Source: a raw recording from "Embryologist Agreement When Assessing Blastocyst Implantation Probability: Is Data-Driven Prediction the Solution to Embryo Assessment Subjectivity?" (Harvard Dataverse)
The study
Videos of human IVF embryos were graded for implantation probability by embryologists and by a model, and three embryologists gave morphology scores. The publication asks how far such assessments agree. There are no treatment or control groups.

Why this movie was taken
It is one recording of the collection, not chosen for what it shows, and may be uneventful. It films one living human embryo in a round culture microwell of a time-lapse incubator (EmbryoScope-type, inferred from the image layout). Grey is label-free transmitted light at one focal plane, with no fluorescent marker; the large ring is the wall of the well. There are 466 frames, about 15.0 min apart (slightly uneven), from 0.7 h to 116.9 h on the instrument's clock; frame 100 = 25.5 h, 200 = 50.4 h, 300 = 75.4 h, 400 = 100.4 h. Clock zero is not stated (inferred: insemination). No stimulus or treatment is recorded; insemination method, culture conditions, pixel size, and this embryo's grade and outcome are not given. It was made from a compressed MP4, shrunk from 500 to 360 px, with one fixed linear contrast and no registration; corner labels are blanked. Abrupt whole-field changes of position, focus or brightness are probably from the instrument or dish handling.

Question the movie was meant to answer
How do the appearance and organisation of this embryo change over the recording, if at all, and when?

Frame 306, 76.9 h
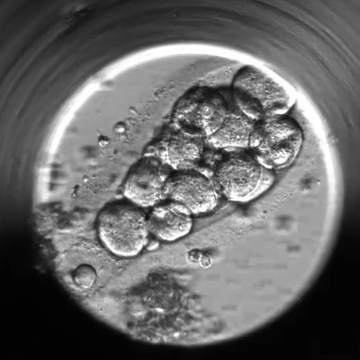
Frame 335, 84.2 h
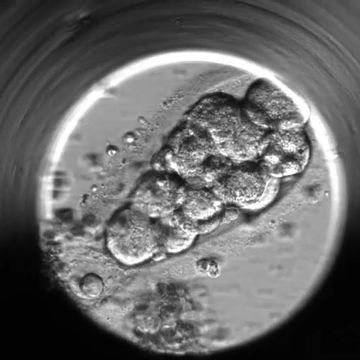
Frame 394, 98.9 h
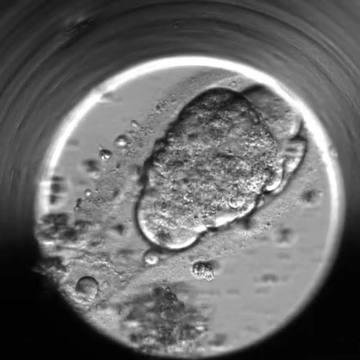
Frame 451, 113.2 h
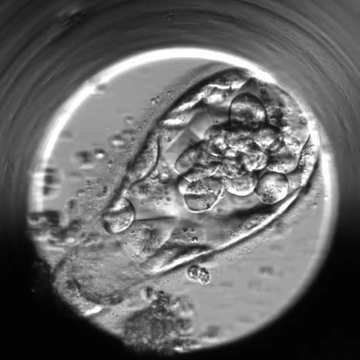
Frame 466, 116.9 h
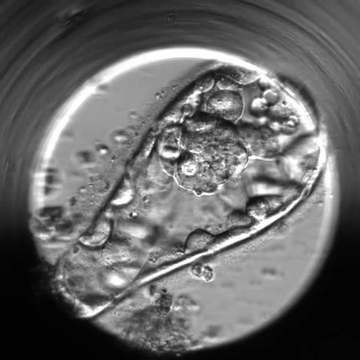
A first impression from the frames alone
The dominant blastocoel changes pole: the first cavity at one end is lost and the opposite end expands. Seen: clear space is wide at the far end at 103.4 h and reduced at 106.9 h, and by 110.2 h that end is filled with cells. A clear lobe then grows from the debris end (110.2-113.2 h), leaving the inner clump near the pole that cavitated first. Known: in mouse, many microlumens exchange fluid until one wins, and zona shape can bias the axis. Inference: the embryo may have reversed its provisional embryonic-abembryonic axis through lumen competition, favoured by spare zona space at the debris end. A leak followed by unrelated new filling, or rotation out of focus, are alternatives.

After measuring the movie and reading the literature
Fluid pocket shrinks, another opens at opposite end
In one elongated human embryo a first fluid pocket shrank abruptly, a second opened at the other end almost two hours later while a remnant of the first was still visible, and nothing measured shows that fluid moved between them or that the embryo's axis reversed.

Two tests that the proposed axis reversal needs could not be run: there is only one focal plane, so fluid movement between pockets cannot be followed, and none of the other three movies opened shows an elongated embryo. What follows concerns one embryo and one event.

A clear pocket opens at the end away from the debris at about 102.4 h and reaches about 1,600 px2 by 104.4 h. At 105.7 h it almost closes within one 15-minute interval. Fixed background patches do not change, so the instrument did not cause it. The whole embryo outline shrinks by 7-10% at the same time in five of five segmentation settings, against a rise of 2-4% in the preceding control interval. A fall in total size points to contraction or leak, although cells leaving the plane could contribute and the outline begins to fall one frame earlier.

A second lumen becomes clear at the debris end at 107.4 h, 1.75 h later, and reaches about 2,100 px2 by 109.9 h. It grows into space the embryo had vacated during compaction. A remnant of the first pocket is visible beside it in three of three frames from 107.4 to 107.9 h. The simple account, first lost and then second expands, is therefore only partly right.

Some measurements favour the first reader. Counting the neighbouring domed clear area, the first end declines almost steadily from about 2,500 to 500 px2 and does not recover. Its later smooth area at 108.7 h is streaky and may be flat cells seen face-on. Between 108.9 and 109.9 h that end fills with cells while the other lumen grows. Exchange in that hour is possible.

Other evidence speaks against a settled reversal. The debris lumen shrinks about 30% at 108.9 h without visible gain elsewhere, and collapses at 113.9 h before refilling. At the end the inner clump lies about two thirds along the embryo near a side wall, with fluid spaces, cells and vesicles beyond it.

Several apparent pockets that become one cavity occur in three of three other movies. The nearest paper opened, PMC6912163, describes pocket coalescence in mouse. PMC8445475 models exchange, merging and biased lumen position, PMC3088645 simulates an elongated zona, and PMC10546075 reviews human blastocyst collapse. What remains as new is one human example of overlapping pockets at opposite poles of an elongated embryo.

The best reading is ordinary multi-site cavitation with contraction and refilling. The role of the zona, the merging and the leak are inferences. Images at several planes from 105 to 110 h would decide.

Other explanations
1. Lumen competition with fluid transfer and axis reversal: about 0.10. For: far-end area falls overall as debris-end area later rises, and 434-438 fits exchange. Against: at 421 the whole outline shrinks and no second lumen is visible for 1.75 h; the lobe falls at 433-434 without visible far-end gain; the final clump is not at the first pole. A small or out-of-plane lumen cannot be excluded.
2. One continuous cavity, or a pocket moving out of the focal plane: about 0.20. For: strong internal rearrangement, and the far end changes from sharp lumen to face-on surface at 431-434. Against as a full account: the outline fall at 421 and real outward growth of the debris lobe. An instrument focus jump is rejected for 416-438.
3. Herniation through a zona opening: about 0.05. The lobe is necked at 446-453 and displaces a debris sphere; faint zona lines appear to run beside it, but the tip is not resolved.
4. Splice or compression artefact: rejected, since fixed patches are continuous.

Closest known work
Nearest: PMC6912163 (opened in passages), mouse: multiple fluid pockets at the base of trophectoderm coalesce over 2-3 h into one lumen that forms the abembryonic pole. Same: several pockets, then one cavity. Differs: mouse, fluorescence, no elongated zona, no abrupt loss of a large first pocket in the passages read. Left as new: one human example in which large pockets at opposite poles of an elongated embryo overlap.
- PMC8445475 (opened in passages): theory of lumens exchanging fluid or merging; unequal pumping can reverse flow or bias position. The Dumortier 2019 experiment it builds on was not opened.
- PMC3088645 (opened in passages): simulation; a 10% elongated zona aligned the axis in 76% of 50 runs. One cavity only.
- PMC10546075 (opened in passages): review of human blastocyst collapse, pooled incidence 37.0%, usually followed by re-expansion.
- PMC8933899 (opened in passages): human blastocoel surface over time; collapse mentioned as a complication.
- PMC5383253: seen in search, not opened.

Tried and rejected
- Earlier wording that the first pocket 'reopens' and that 'both ends enlarge' at 430-433: withdrawn. Total far-end clear area does not recover, and the 433-434 area is ambiguous.
- First outline method: it cuts off the lobe at 414 and from 434 on. Repeat with five settings: consistent at 416-418 and 420-421, looser at 419 and 422, and unreliable from 424 on, where it jumps to inner edges; only the 417-422 comparison is used.
- Local texture along the axis: follows the debris lobe, fails at the far end.
- Automatic tip trace: jumps at 414 and 424-426 and fails from 447.
- Instrument focus or drift: rejected for 416-438; drift of 2-10 px appears only from about 441.
- Other focal planes: not available. Literature searches were used up.

